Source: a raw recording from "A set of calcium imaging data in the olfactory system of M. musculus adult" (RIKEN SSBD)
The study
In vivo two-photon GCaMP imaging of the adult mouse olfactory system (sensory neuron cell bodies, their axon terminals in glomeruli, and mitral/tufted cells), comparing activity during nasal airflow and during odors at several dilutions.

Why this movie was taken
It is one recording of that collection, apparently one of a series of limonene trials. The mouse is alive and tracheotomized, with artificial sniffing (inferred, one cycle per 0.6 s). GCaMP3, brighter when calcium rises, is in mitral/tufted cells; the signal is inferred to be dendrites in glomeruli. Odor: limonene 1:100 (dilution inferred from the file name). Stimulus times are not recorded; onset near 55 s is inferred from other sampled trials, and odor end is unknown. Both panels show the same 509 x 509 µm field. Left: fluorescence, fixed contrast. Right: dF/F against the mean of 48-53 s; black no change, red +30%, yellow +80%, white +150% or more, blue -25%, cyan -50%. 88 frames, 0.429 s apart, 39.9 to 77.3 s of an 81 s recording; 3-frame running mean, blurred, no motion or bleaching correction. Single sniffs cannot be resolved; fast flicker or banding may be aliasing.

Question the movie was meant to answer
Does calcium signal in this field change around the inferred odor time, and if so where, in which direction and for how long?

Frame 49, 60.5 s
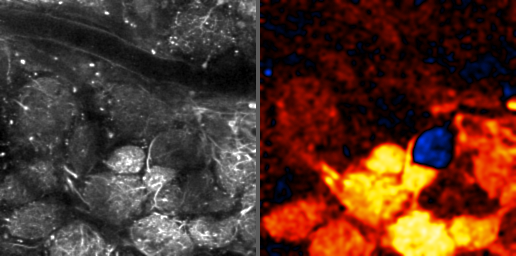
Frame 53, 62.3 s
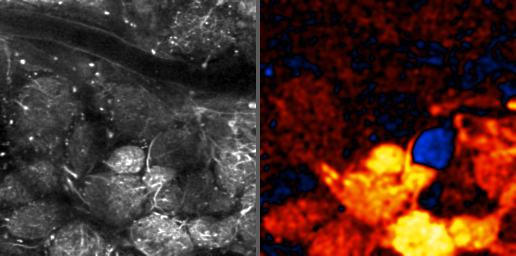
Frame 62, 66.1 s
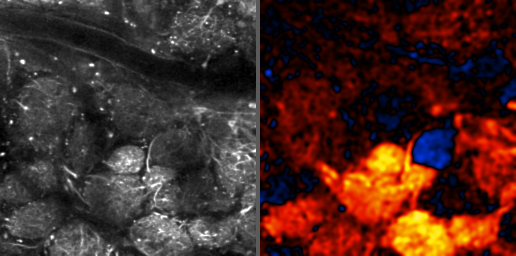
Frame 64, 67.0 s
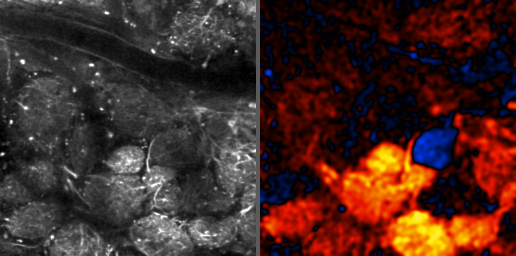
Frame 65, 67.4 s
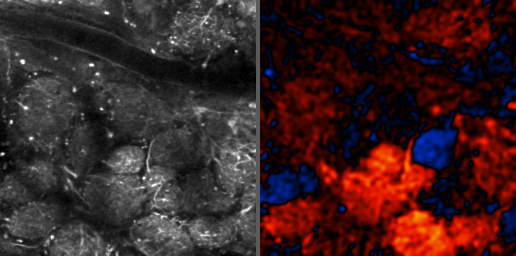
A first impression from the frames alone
A thin signal decrease appears along the vessel late in the odor response and outlasts it, perhaps vasodilation. From about 60.5-62.3 s small decreases collect over the vessel end, and by 64.4-70.9 s a thin low line follows its wall. It builds seconds after onset and is still visible after excitation collapses. In other work, odor dilates bulb vessels with such a delay; a widening dark lumen displacing labelled tissue would leave a low rim like this. The notes treat the vessel only as a landmark. The dark lumen makes dF/F noisy and slow drift could draw the same line, so this is a lead, not a measurement.

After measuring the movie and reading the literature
Vessel wall shifts outward seconds after odor
In all three limonene trials examined, one short stretch of the wall of a single large vessel in one mouse olfactory bulb field moved outward by about 1 to 2 micrometres some seconds after the nerve response began and mostly returned after it ended; the dark line in the movie is mainly this movement, and its cause is untested.

Limits first. No plasma dye, line scan, z-stack or odor-free trial was available, and the only test of dilation possible here, outward movement of the opposite wall, failed to support it: the lower wall moved slightly inward in 2 of 3 trials and outward in 1 of 3, all within its noise. So vasodilation is unproved.

What is seen is narrower. Odor excites mitral and tufted cell dendrites at about 55 s. Some 4-6 s later, in 3 of 3 limonene trials, a 60-um stretch of the upper wall of one large vessel, facing the bright-dendrite glomerulus, begins to move outward. It reaches 1.8, 0.9 and 1.4 um, against pre-odor noise of about 0.2 um SD, is still displaced after the dendritic signal collapses near 68 s, and is half-recovered at 75-77 s. The dark line is the trace of this movement: in main the inner side of the wall loses up to 32% while the outer side gains up to 9%, and displacement explains 85, 62 and 75% of the local residual change. The result survives four baselines and four fit windows; late glow alone would produce a false shift of only 0.01-0.04 px. Averaging over three frames cannot make a movement this long, but a single plane leaves a small axial shift possible. The flecks over the dark vessel end are noise.

The movement is local but not unique. The whole field shifts slowly in every trial, and the rim stands at the 95th, 89th and 95th percentile of patches after the field median is removed. Eight bright spots above the wall tend to move less with distance (rho 0.87, 0.72, 0.61; p below 0.05 in 2 of 3). Landmarks far away neither blur nor dim on average, although one spot near the rim dims by 12-19%.

The cause is inferred. Bulb vessels respond to odor later than glomeruli, and bulb blood flow rises over seconds and returns slowly after nerve stimulation, so a vascular or blood-volume cause is the likeliest (about 65%). The force could come from this lumen (about 30%), a hidden neighbour, perivascular space, swelling elsewhere or a systemic pressure change.

The nearest known result, PMC7441569, shows cortical tissue pushed outward by dilating arterioles, and PMC12119086 describes the apparent fluorescence loss this causes. What remains new is modest: one bulb vessel, three trials with odor, presumably one mouse. The source paper could not be opened. The useful lesson is ordinary: in unregistered movies, a thin late negative line beside a vessel should be read as motion first.

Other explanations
1) Rigid field drift. Landmarks elsewhere also move slowly (median dx -0.32, -0.18, -0.32 px; dy -0.17, -0.03, -0.05). Not the sole cause: after subtracting the field median the rim deviates by 0.54, 0.40, 0.54 px. But that is only the 95th, 89th and 95th percentile of all patches, so the rim is one strong part of a wider non-rigid deformation, not unique. About 8% as sole cause.
2) Small focus (z) shift across an oblique wall. Far landmarks keep median amplitude (1.00-1.01) and width (1.00-1.01), against gross defocus. Against this defence: one near-rim spot (171,50) dimmed to 0.81-0.88 in 3 of 3, and others changed up to +20%. A sub-micrometre axial shift is not excluded. About 15%.
3) Calcium decrease in processes on the wall. Against: dipole, half-maximum shift, explained variance. 15-38% of the residual image change is left unexplained, so a small part is possible. About 4% as main cause.
4) Late brightening of the upper-right glomerulus biasing the edge: tested, false shift 0.01-0.04 px. Under 2% as bias. Its swelling should push the wall into the lumen (inference), opposite to what is seen.
5) Neuronal or axonal swelling elsewhere, or a systemic pressure or breathing change: untested, timing does not exclude it. About 15%.
6) Low-light noise: explains the vessel-end flecks, not the rim.

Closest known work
Nearest: PMC7441569 (passages opened). Two-photon imaging in awake mouse cortex, 21 vessels in 7 mice: dilating arterioles displace YFP-labelled tissue radially outward, tissue moving 20-80% as far as the wall. Same: micrometre tissue movement seen with fluorescent landmarks. Differs: cortex, penetrating arterioles, lumen dye, awake. Left as new: only that a similar-sized, delayed wall movement is seen around odor time at one surface vessel of the bulb, on GCaMP label alone.
PMC12119086 (passages opened): says tissue deformation by vessel diameter changes yields apparent two-photon fluorescence decreases near vessels. Same artefact class; cortex, GFP, no odor.
PMC5066842 (passages opened): odor-evoked vascular signals and blood flow in bulb lag odor by more than 1 s and glomerular signals by about 1 s. Same: odor, bulb, delayed vessels. Differs: no wall displacement, shorter delay than the 4-6 s here.
PMC10717392 (passages opened): electrical olfactory nerve stimulation in rat; bulb flow rises from 1-3 s, peaks near the end of 5 s, returns slowly. Differs: flow, not geometry.
PMC7481125 (abstract in search only): stimulus-induced pial artery dilation in awake mice.

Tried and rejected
Measurements against the reading: the lower wall did not move outward in 2 of 3 trials and is too noisy to settle it (SD 0.25-0.31 px). Width is at most about 2 SD above pre-odor and dips at 56-58 s in 2 of 3. The rim is only the 89th-95th percentile of field patches. In Limonene_4, the spot beside the rim at (153,52) moved only -0.13 px vertically, and 5 of 8 near spots moved upward more than the far median (7 of 8 in main, 6 of 8 in Limonene_6). The Limonene_4 2D fit gave only -0.20 px vertically, with +0.22 px horizontally; for an oblique wall these combine (aperture problem), so the 1D normal fit was used. In Limonene_6 the upper wall at x=30-110 moved inward by up to 0.76 px (mostly about 0.3), so the sign differs along the vessel.
Also: whole-field phase correlation gave 0.0-0.25 px and missed the local movement. Limonene_3 could not be opened. One timing script failed and was redone. Vessel-end decrease is within noise.
Could processing have made it? The movie is a 3-frame mean, lightly smoothed, 8 bit with gamma 0.8, undone before measuring. A 1.3 s average cannot create a displacement lasting over 10 s. The fixed dF/F baseline does turn wall movement into a dark line; that is the explanation of the line. Choice of baseline and fit window does not create the shift. It is a single plane, not a projection; out-of-plane movement therefore remains possible.

